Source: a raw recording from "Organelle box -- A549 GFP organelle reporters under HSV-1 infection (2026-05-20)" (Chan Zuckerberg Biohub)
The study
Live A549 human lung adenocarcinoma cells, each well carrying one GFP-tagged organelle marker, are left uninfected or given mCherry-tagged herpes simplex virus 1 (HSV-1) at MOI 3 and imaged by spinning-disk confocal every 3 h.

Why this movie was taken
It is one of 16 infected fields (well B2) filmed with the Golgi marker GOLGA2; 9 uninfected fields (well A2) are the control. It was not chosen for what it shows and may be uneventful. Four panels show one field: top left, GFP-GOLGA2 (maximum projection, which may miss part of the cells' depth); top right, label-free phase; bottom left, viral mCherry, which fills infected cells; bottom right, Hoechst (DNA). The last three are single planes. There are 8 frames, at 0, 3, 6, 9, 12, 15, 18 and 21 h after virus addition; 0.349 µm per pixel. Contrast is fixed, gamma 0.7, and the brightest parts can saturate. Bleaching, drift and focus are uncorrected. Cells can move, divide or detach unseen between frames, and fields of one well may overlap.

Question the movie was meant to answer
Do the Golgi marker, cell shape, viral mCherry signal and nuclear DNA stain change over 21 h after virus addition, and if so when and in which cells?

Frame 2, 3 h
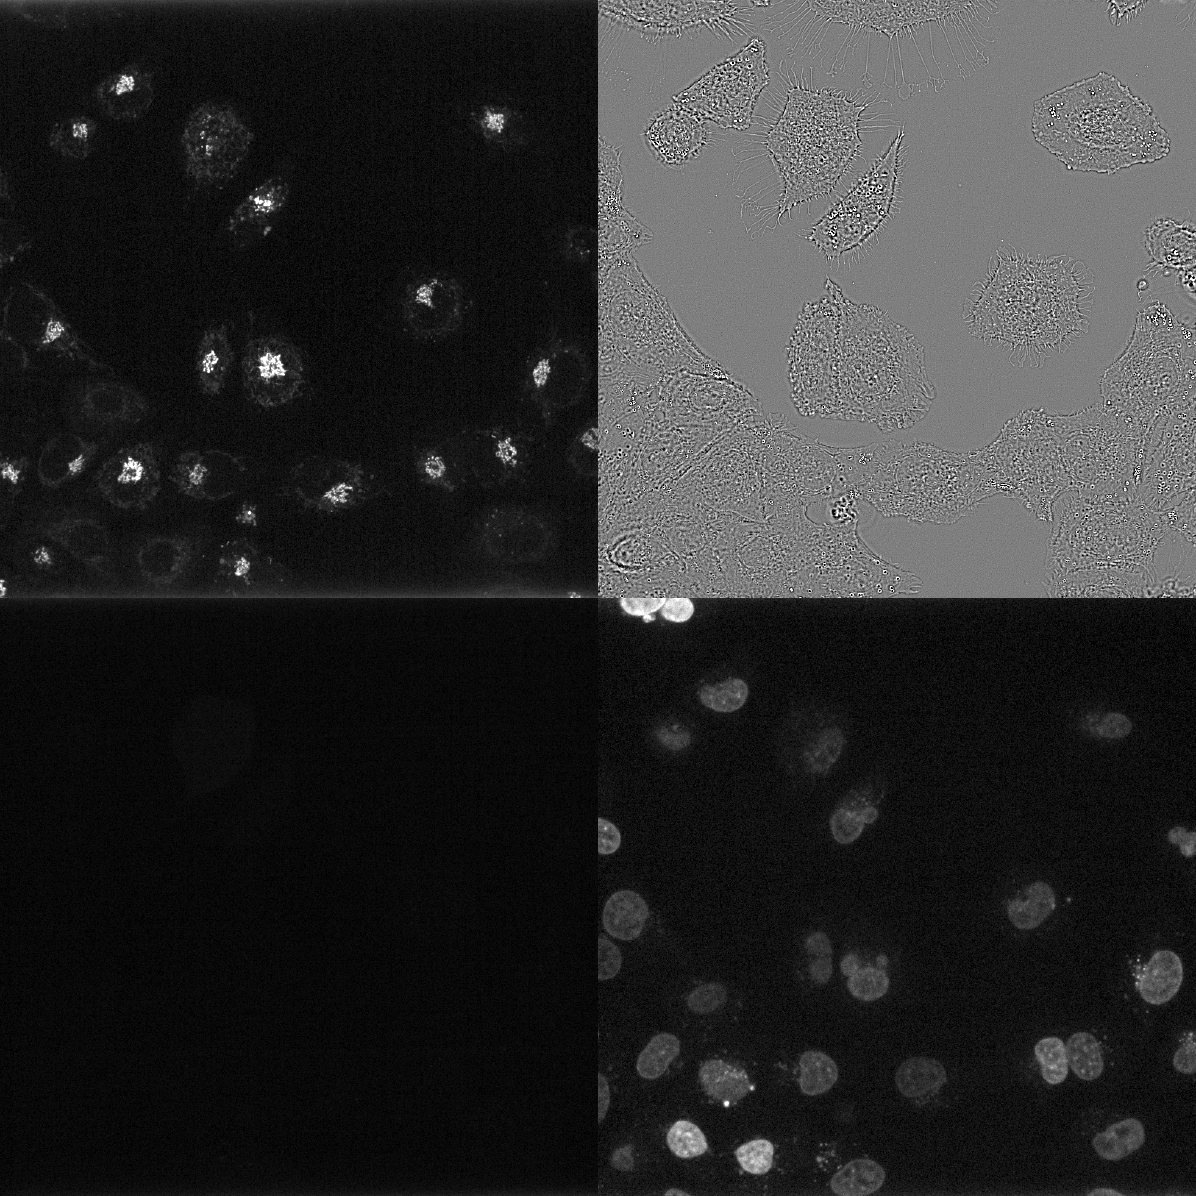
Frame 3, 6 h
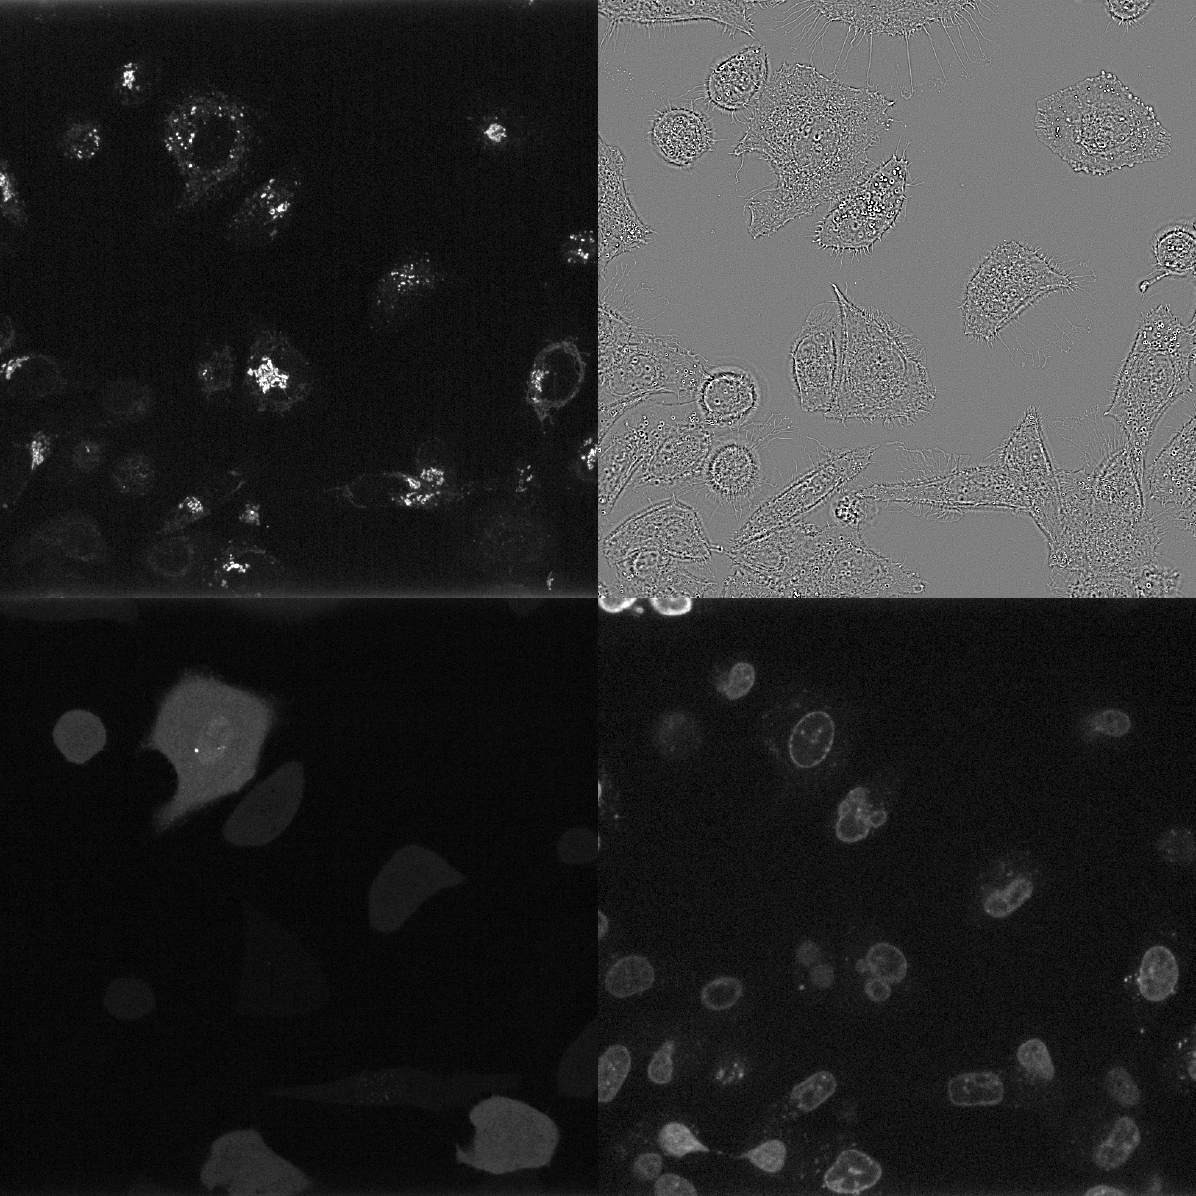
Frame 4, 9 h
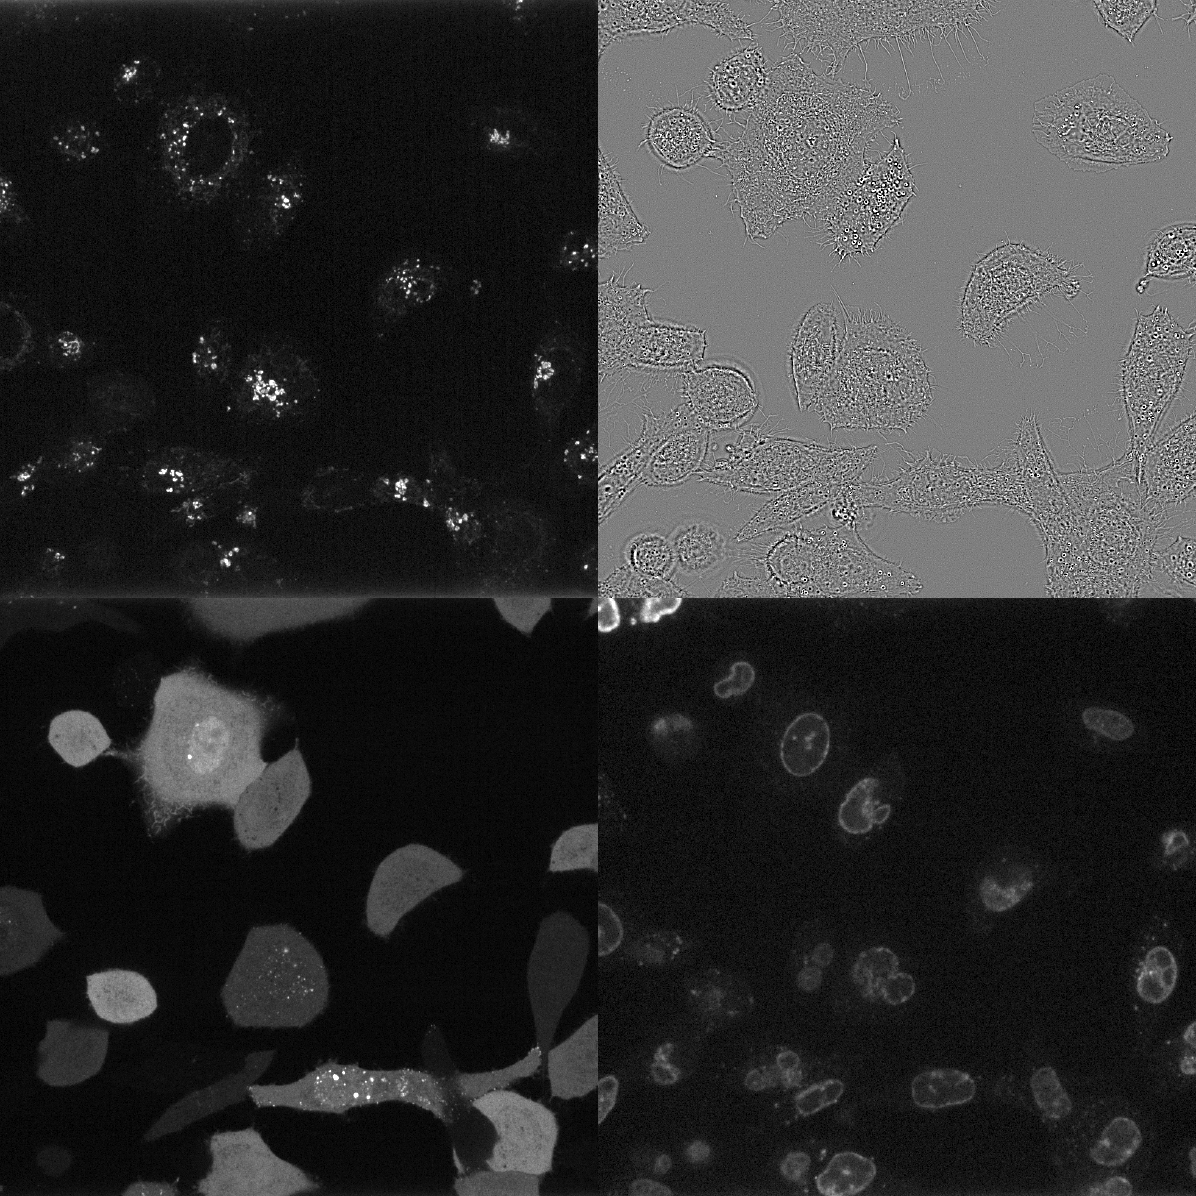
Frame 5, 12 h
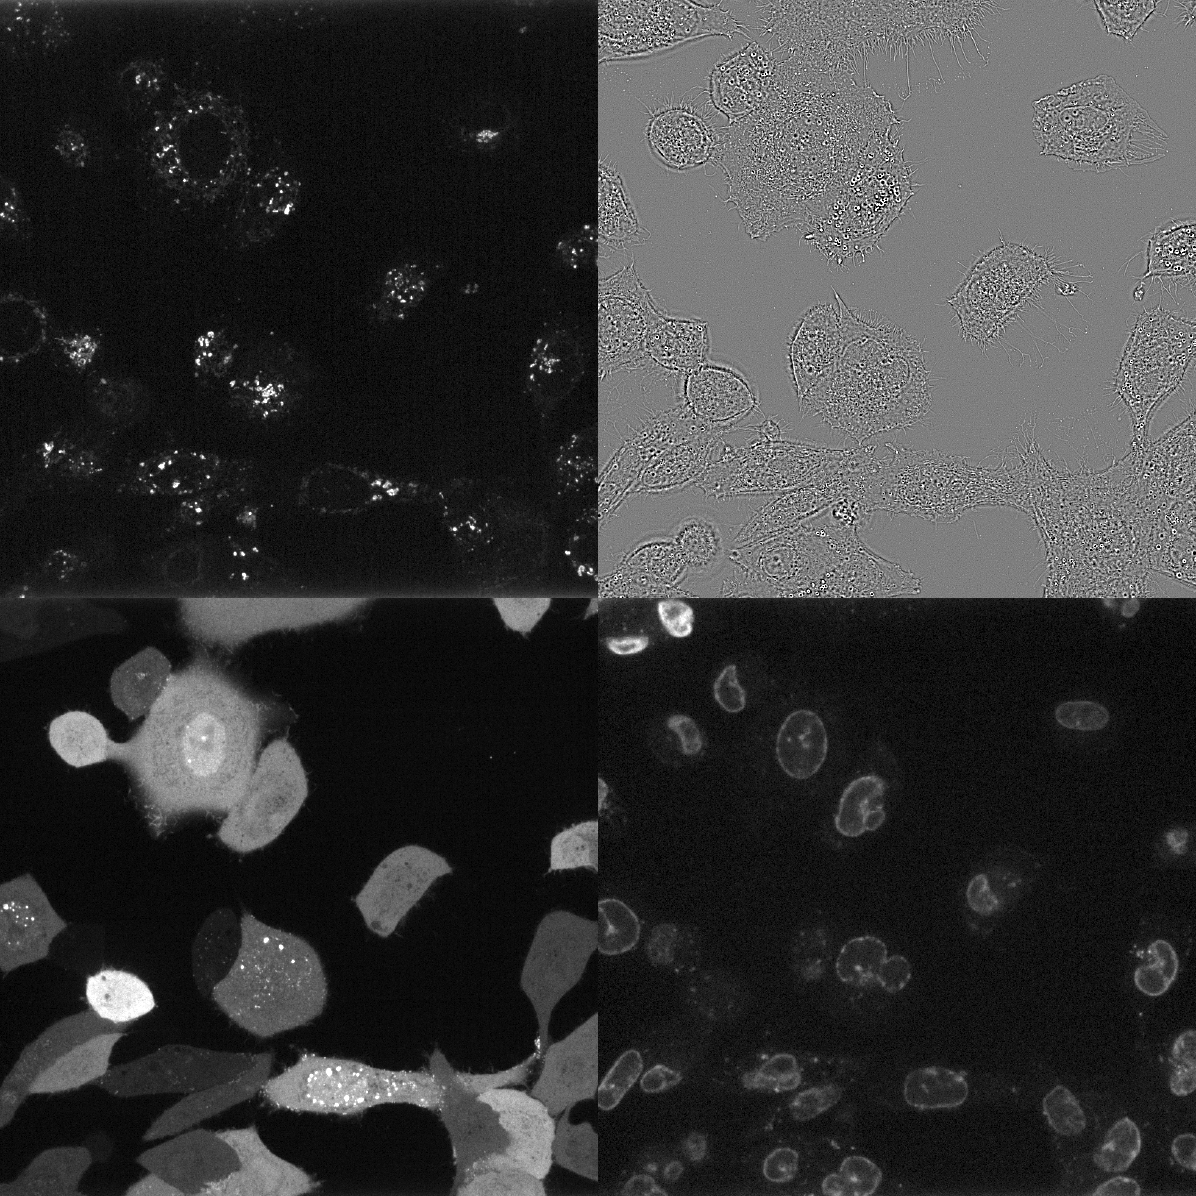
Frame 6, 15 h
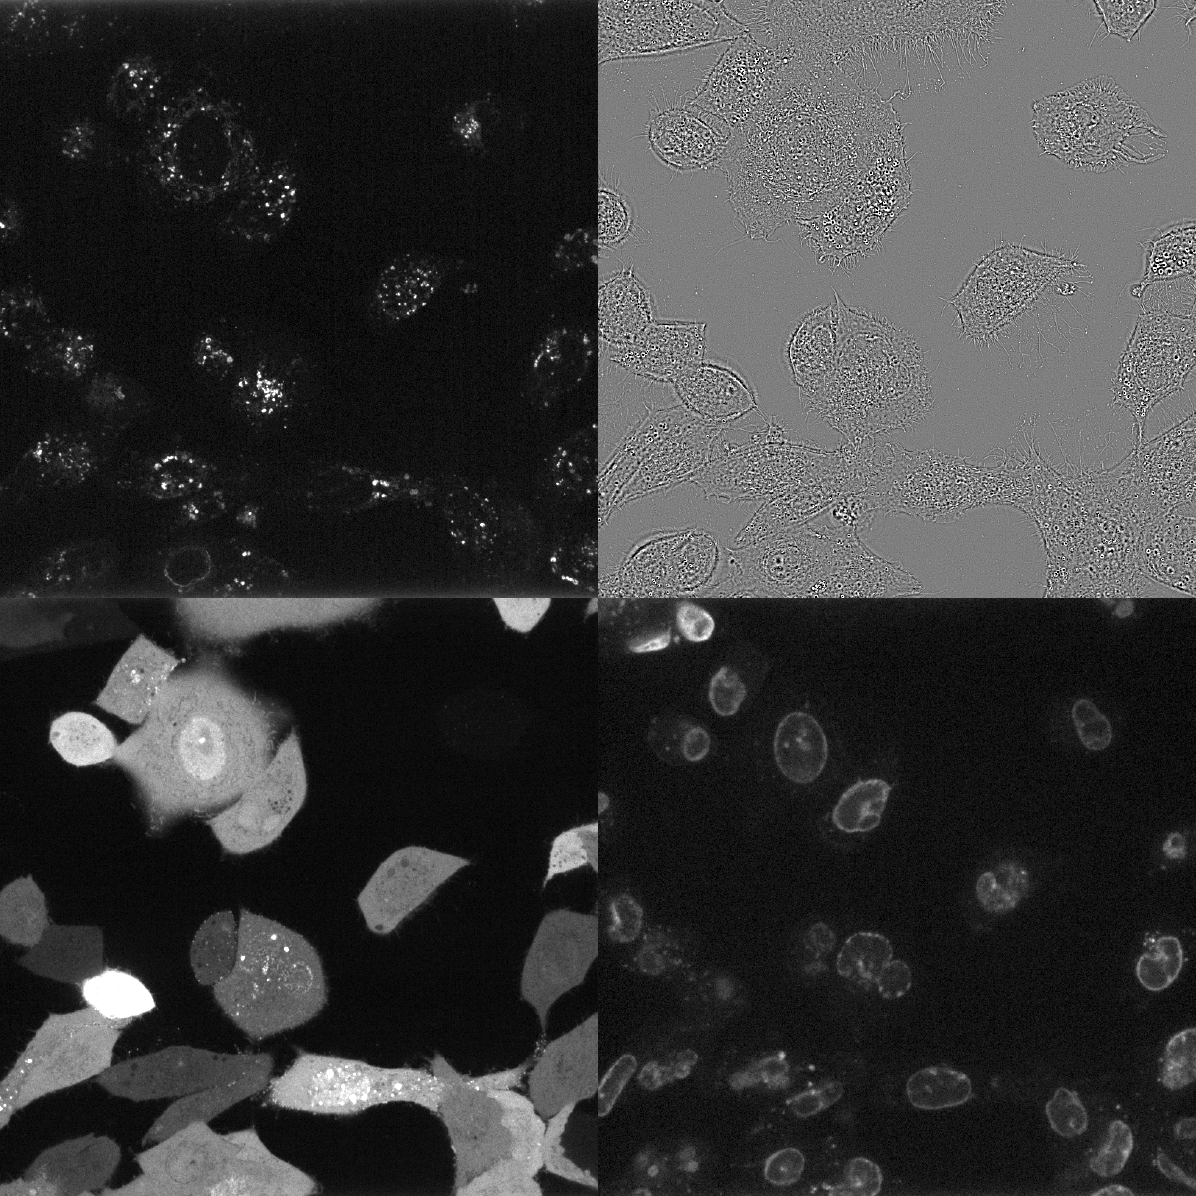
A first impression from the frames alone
Cells contract around first viral expression, then respread while mCherry keeps rising. Seen: the leader pulls in, leaving retraction fibres, when its mCherry is first detectable at 3 h. By 6 h it is spread again and much brighter. The upper-right cell draws back one side at 12-15 h, as its mCherry becomes barely detectable, and is a spread polygon by 18 h. The same sequence about 9-12 h apart suggests it follows each cell's own infection clock rather than a shared disturbance such as the medium change. Known: HSV-1 rounding is usually described as a late, progressive effect. Inference: entry signalling or an early gene product may cause a brief rise in contractility that later expression or cell adaptation relieves. Ordinary motility remains possible for a single cell.

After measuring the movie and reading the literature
Some infected cells shrink, then spread again
Around the time lung cells first show a herpes virus signal, many pull in their edges, and roughly half of those that clearly shrink later cover much of the lost ground again, although what causes this was not tested.

Not tested, and needed for cause: mock or UV-inactivated virus, a ROCK or myosin inhibitor, faster imaging, a second infected well. What follows is timing, not mechanism.

Both cells named by the first reader do what was described. The upper-centre cell falls from about 2400 to 1050 µm² between 0 and 3 h, leaving retraction fibres on its former outline as mCherry first appears, and is back to about 2120 µm² by 9 h while mCherry climbs. Its nucleus stays in interphase, so this is not mitosis. The isolated upper-right cell shows a milder, one-sided version: 1106, 902, 873 and 1140 µm² at 9, 12, 15 and 18 h, with clear mCherry only from 15 h, so its retraction leads detection.

Across four infected fields of one well, 87 automatic onset regions lose most area in the interval ending one frame before first mCherry (0.130) and little afterwards (0.033 at +3 h). Of 61 with a marked loss, 48 peak at that interval or at onset, and 13 earlier. Shuffling onsets within fields gives 0.087 against 0.109 observed, 0 of 3000 as high. So there is an own-clock component, but it sits on a larger shared early loss. The onset interval alone is not significant (p=0.21), area gain is also high one frame before onset, and only 8 regions switch on at 15 h or later. Two uninfected fields advance steadily with little edge loss, though they are denser and in another well.

Clear dips are a minority of regions: 14, 33 or 41 of 87 by threshold. Of these 13, 22 and 19 regain at least half the loss by 18 h; late debris inflates this. The mCherry outline, less affected by debris, grows by more than 15% after onset in about 38 of 79 regions and shrinks by that much in about 5. The centre-right cell never respreads. The honest claim is 'some contract, and roughly half or more of those respread'.

Raised contractility, weakened adhesion, a viral early product or an entry signal all remain possible. Neighbour pulling, region misassignment and earlier detection of thicker cells could each sharpen or blur the alignment. Projection is not the source: phase and mCherry are single planes, and the fibres mark real withdrawal.

The record has no paper. The nearest result opened is vaccinia F11-driven contraction followed by respreading. A holo-tomography study reports volume cycles for vaccinia but not HSV-1, with HSV-1 images jumping from 0 to 8 h. A review says the KSHV kinase contraction is apparently not conserved in HSV-1. Ten open-literature searches found no HSV-1 report of this sequence; older or closed papers may hold one. I rate it a new case of a known kind.

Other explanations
1. Shared disturbance (virus/medium addition, temperature, light): must explain much of the early loss, since the shuffle null is 0.087 of 0.109. As the sole cause, about 0.12: it does not explain the within-field excess or the isolated cell at 12 h, and controls (another well, mock handling unknown) do not show it.
2. Ordinary motility or crowding: controls advance steadily, with several-fold lower loss per edge, but are denser and close up. Sole cause about 0.07; possible for any single cell.
3. Mitotic rounding: excluded for the leader by its interphase nucleus; not checked cell by cell. About 0.03.
4. Neighbours: early-infected cells pull on or free their neighbours, and nearest-region assignment mixes cells. Probably contributes to the -6 h loss and to the gain at -3 h; not needed for the isolated upper-right cell.
5. Detection bias: a thicker contracted cell crosses a single-plane mCherry threshold sooner, which could pull apparent onset towards the dip and cannot be ruled out as part of the alignment. It does not cause the dip or its reversal.
6. Segmentation and debris: late debris and filled fibre fields inflate phase area and hence recovery; this weakens the population recovery counts, not the two traced cells.

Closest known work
NEAREST: PMC5425256 (opened, passages): vaccinia makes HeLa and U-2 OS cells contract, maximal about 3 h 40 min, then respread; needs F11 and RhoC-ROCK. Same shape sequence; different virus, known mechanism, prominent blebbing. Left as new: a similar sequence in HSV-1-infected A549, linked to each cell's reporter onset, mechanism unknown.
PMC6249643 (opened, passages): vaccinia volume cycles, abstract says not HSV. HSV-1 in HeLa was imaged at 0, 8, 10 h onward with cytopathic effect from 8-10 h. Volume rather than area, and the sampling skips most of this window.
PMC5850386 (opened, passages): review of HSV entry Rho/myosin signalling and US3 effects; KSHV thymidine kinase contracts cells via RhoA-ROCK, 'apparently not conserved in HSV-1'.
PMC10385634 (opened, passages): HSV-1 ICP4-Rap1b, stress fibres and protrusions; cites biphasic F-actin dynamics in HSV-1-infected neuronal cells (cited paper not opened).
PMC5671993 (opened, passages): onset of HSV-1 expression varies by over 3 h between cells; no shape result in passages read.
PMC5676043 (opened, passages): single-cell HSV-1 time-lapse; motility predicts expression; no contraction in passages read.
PMC9262197 (opened, passages): staged HSV-1 organelle remodelling; not area.

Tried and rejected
Field coverage alone (B2_3 0.655 at 0 h, 0.544 at 6 h, 0.646 at 18 h; controls rise) cannot separate own clock from shared time, so onsets were shuffled within fields. The 119-component caller split positive cells into false late onsets; nucleus and solidity filters left 87, which still include some fragments, so they are regions, not curated cells. Spearman rho 0.61 between peak loss and onset was not adjusted for field or neighbours and is not relied on. 'All cells respread' and 'most cells clearly dip' are rejected. Drift was not measured separately. Artefact check: phase and mCherry are single planes and the GFP maximum projection was not used, so projection did not create this; a single plane could miss very thin lamella, but fibres lying bare on the old outline show true withdrawal. No time averaging; the 3 h spacing hides the true duration and order within a frame. A sixth movie was refused.

